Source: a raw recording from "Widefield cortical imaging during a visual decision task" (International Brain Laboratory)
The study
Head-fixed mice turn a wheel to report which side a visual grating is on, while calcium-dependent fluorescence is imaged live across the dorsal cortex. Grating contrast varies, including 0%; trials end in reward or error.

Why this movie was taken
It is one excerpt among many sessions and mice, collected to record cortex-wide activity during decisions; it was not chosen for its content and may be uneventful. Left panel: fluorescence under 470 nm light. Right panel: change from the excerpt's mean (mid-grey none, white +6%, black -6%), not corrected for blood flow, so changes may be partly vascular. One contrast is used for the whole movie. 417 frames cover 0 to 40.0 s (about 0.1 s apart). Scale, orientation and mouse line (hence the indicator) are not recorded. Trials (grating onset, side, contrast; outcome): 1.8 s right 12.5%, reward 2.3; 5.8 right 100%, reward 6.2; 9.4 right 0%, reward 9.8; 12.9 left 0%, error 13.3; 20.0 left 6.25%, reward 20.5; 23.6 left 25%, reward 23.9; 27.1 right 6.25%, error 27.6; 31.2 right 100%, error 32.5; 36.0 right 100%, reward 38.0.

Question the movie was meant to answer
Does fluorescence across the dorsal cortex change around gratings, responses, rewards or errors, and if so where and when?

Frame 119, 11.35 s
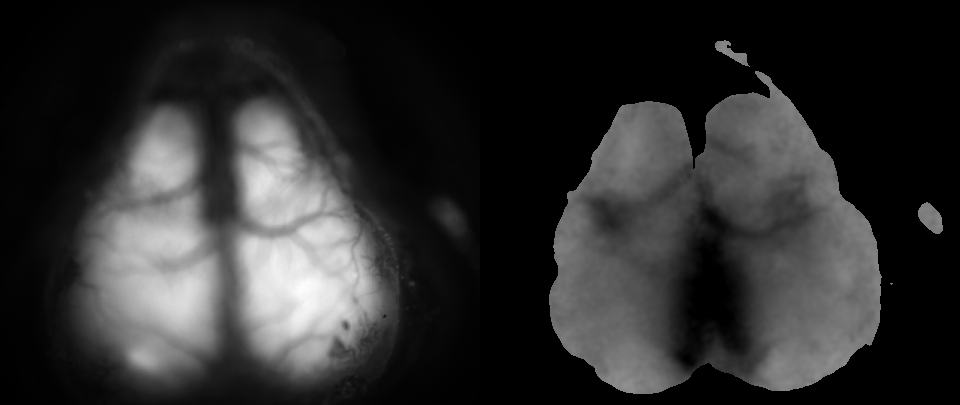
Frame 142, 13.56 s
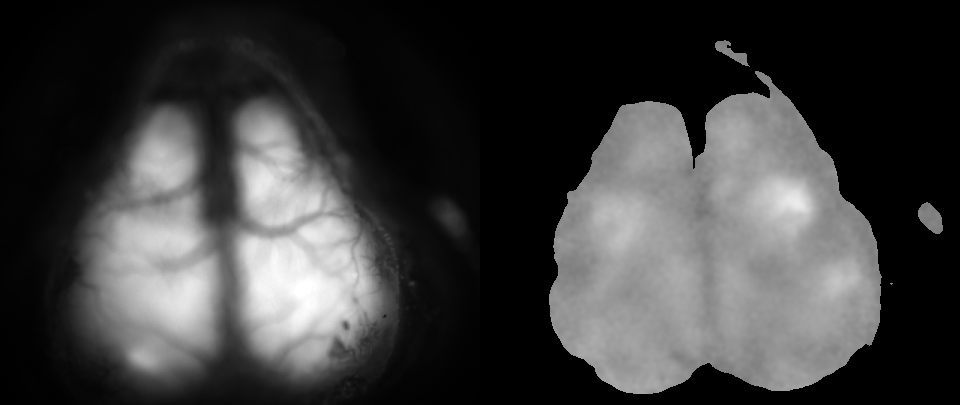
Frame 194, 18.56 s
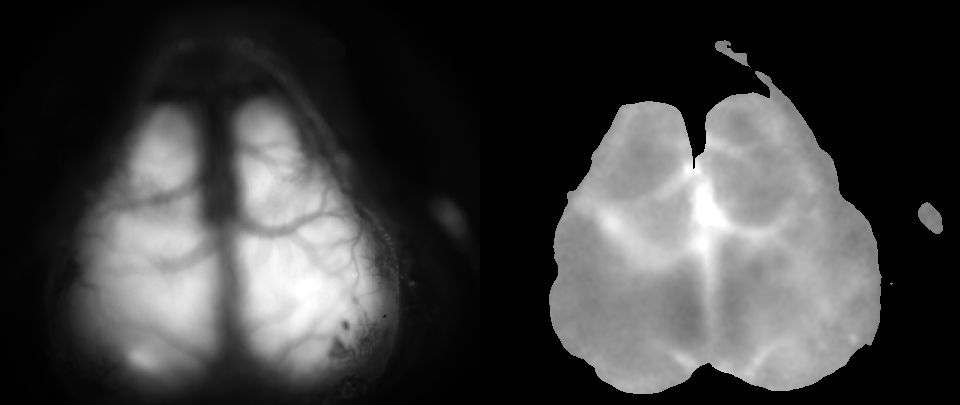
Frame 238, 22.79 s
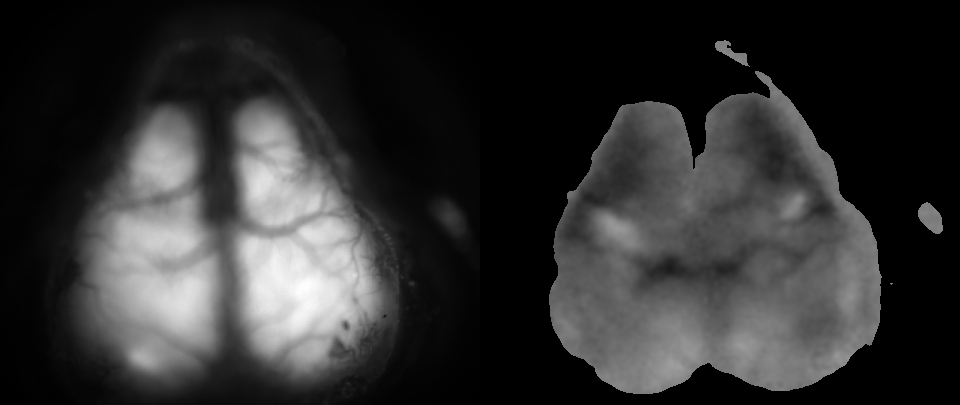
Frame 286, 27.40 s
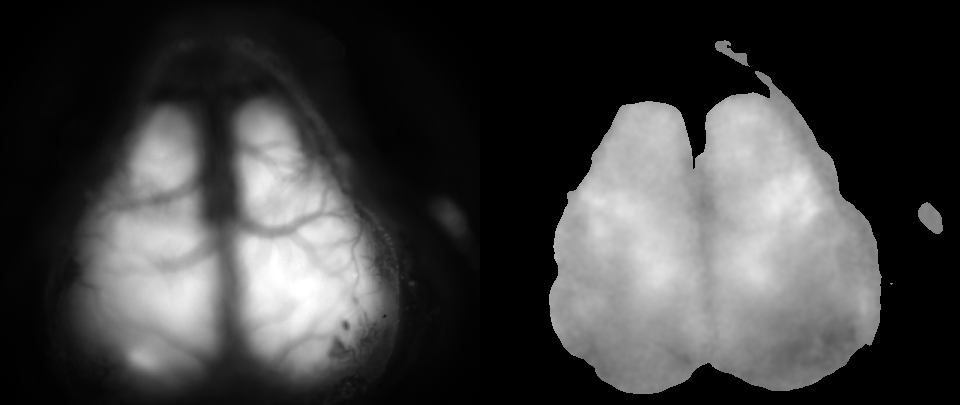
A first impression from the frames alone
Abrupt, repeated two-lobed retrosplenial shutdowns inside quiet periods. The frames show two mirror-image lobes going from near mean to far below it within 0.2-0.3 s and largely recovering within a few tenths of a second, often twice about 0.5-0.7 s apart (11.54 and 12.02 s; 34.71 and 35.38 s). At 34.71 and 35.38 s a narrow strip at the posterior midline stays less dark than the lobes, so the deepest change is in tissue and not in the sinus. Hyperaemia normally takes seconds, so a brief pause in firing fits better. Inference: these may be cortical down-states during quiet wakefulness or pauses linked to hippocampal ripples, both of which involve retrosplenial cortex in other work. Neither can be tested here.

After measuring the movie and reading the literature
Brief two-sided dips near mouse cortex's rear midline
In one 40-second movie of a mouse doing a visual task, fluorescence in a pair of patches beside the rear midline of the cortex (probably retrosplenial cortex) dropped abruptly seven times, typically by about 6% in a third of a second; a brief pause in nerve-cell activity is more likely than a blood-flow change, but no recording here separates the two.

What cannot be tested comes first. Whether these dips are calcium or blood needs the isosbestic channel; whether cells fall silent needs unit recordings; what triggers them needs hippocampal, wheel or video data. None is available, so the cause is inferred.

What is seen: in this movie, tissue on both sides of the posterior midline darkens abruptly seven times by one criterion, against one sign-flipped rise. The clearest fall from about -1% to -7% in 0.3 s, at 11.4 and 34.7 s in the raw panel. The right panel clips these events and is relative to the excerpt's mean, but the raw panel shows them with the same sizes, so display, averaging and excerpting did not create them. Motion is within 0.06 pixel. Phase-randomised surrogates never match the skew, and the seven maps are alike (r 0.81, against 0.35 for other large falls of the same patches).

Parts of the first description fail. Only 3 of 7 dips regain more than half of the fall within 0.5 s. Pairs 0.5-0.7 s apart are no commoner than chance (p=0.34). The midline is clearly less dark than the lobes at 34.71 s only. Sensorimotor fluorescence is below its mean at 7 of 7 dips, but not significantly low beforehand, and behaviour was not recorded.

The dips repeat clearly in 2 of 5 other movies: the same mouse next day (6 v 0) and FD_28 (12 v 1). They are weak in two (6 v 4, 11 v 6) and absent in FD_21 (0 v 16). All six movies give 42 v 28, p=0.06, so no claim is made beyond these sessions.

A brief fall in neural activity is favoured at about 65%. For it: speed, little vessel pattern in most dips (35 of 42), and a frame in which veins are bright while the lobes are dark. Against it: lobes fall more than the sinus in only 11 of 42 dips and the sinus rises in only one, so the dissociation rests on one clear example. Blood volume keeps about 25%. In three movies the dip maps are no more alike than those of other large falls, so they may be the steep end of ordinary fluctuations.

Sensorimotor fluorescence also falls by more than 1% in 29 of 42 dips, which fits the end of a movement. The nearest known result is the post-ripple voltage drop, strongest in agranular retrosplenial cortex of awake mice (PMC9876570); silent periods are known from retrosplenial probes too (PMC7181800). What is left as new is modest: single events visible in one-photon imaging during a task. The record has no paper, and the IBL passages read do not mention such dips.

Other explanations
1. Blood volume or venous absorption, about 25%. For: uncorrected 470 nm; the sinus usually falls as much as the lobes (31 of 42 dips). Against: speed; little vessel pattern in most dips; frame 117. Needs the isosbestic channel; not available.
2. As trigger of a neural fall: end of movement or arousal, with an undershoot as a broad activity drop begins (about 45%). For: sensorimotor fluorescence falls by more than 1% in 29 of 42 dips and is below mean in 34 of 42 (7 of 7 here); triggered averages sit on the descent. Against: sensorimotor cortex above mean in 8 of 42 dips (examples). Needs wheel/video.
3. As trigger: post-ripple inhibition or local awake down-state (about 35%, may overlap with 2). For: area and sign match PMC9876570. Against: no hippocampal or unit signal; excess of between-trial dips not significant (p=0.08); no special interval (p=0.34).
4. Motion, focus, lamp or display, under 3%.
5. Noise picked by thresholding: under 3% for the main movie (surrogates); not excluded for FD_36 11-14.

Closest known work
Nearest: PMC9876570 (opened by passages). Awake mice, widefield voltage and glutamate imaging with hippocampal LFP; voltage falls after ripples, strongest and fastest in agranular retrosplenial cortex, a dark posterior-medial patch (Fig. 2A caption); local awake down-states are discussed. Same: area, sign, wakefulness, patch position. Differs: voltage rather than widefield calcium (their calcium imaging was two-photon, with rising and falling cells); ripple-triggered averages; no decision task. Left as new: single events visible in one-photon 470 nm imaging during a task, cause unproven.
PMC7181800 (opened by passages): silent periods between activity packets at 3-10 Hz in granular retrosplenial units of awake mice; faster, electrical.
PMC7007963 (abstract only): retrosplenial cells after ripples in slow-wave sleep.
PMC12894671 (abstract only): 5-Hz retrosplenial oscillations by voltage imaging.
PMC11116703 (abstract only): retrosplenial calcium component under anaesthesia.

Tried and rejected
- Doublet rhythm: null (p=0.34); no autocorrelation peak at 0.5-0.7 s.
- Sensorimotor level 0.6 s before dips v circular shifts: p=0.13, 0.98, 0.37, 0.73, 0.14 in five movies.
- Lobes deeper than sinus as a general rule: 11 of 42.
- Stereotyped map as a general rule: exceeds other large lobe falls in the two late FD_36 sessions (0.81 v 0.35; 0.75 v 0.65) but not in the other three with dips. An earlier comparison in a check (0.83 v 0.38) mixed two kinds of correlation and is withdrawn.
- Lobes-minus-adjacent skew is not negative in FD_36 11-14 (+0.04, p=0.62) or FD_21 (+0.94); adjacent cortex is itself negatively skewed in FD_36 11-14, FD_28 and FD_14.
- Lobes-minus-sinus skew is negative in all six movies partly because the sinus flickers upward; not used.
- First detector on raw lobe signal: too permissive. Fast PC1 is mostly sinus pattern.
- A check failed on syntax; a check refused (search limit).

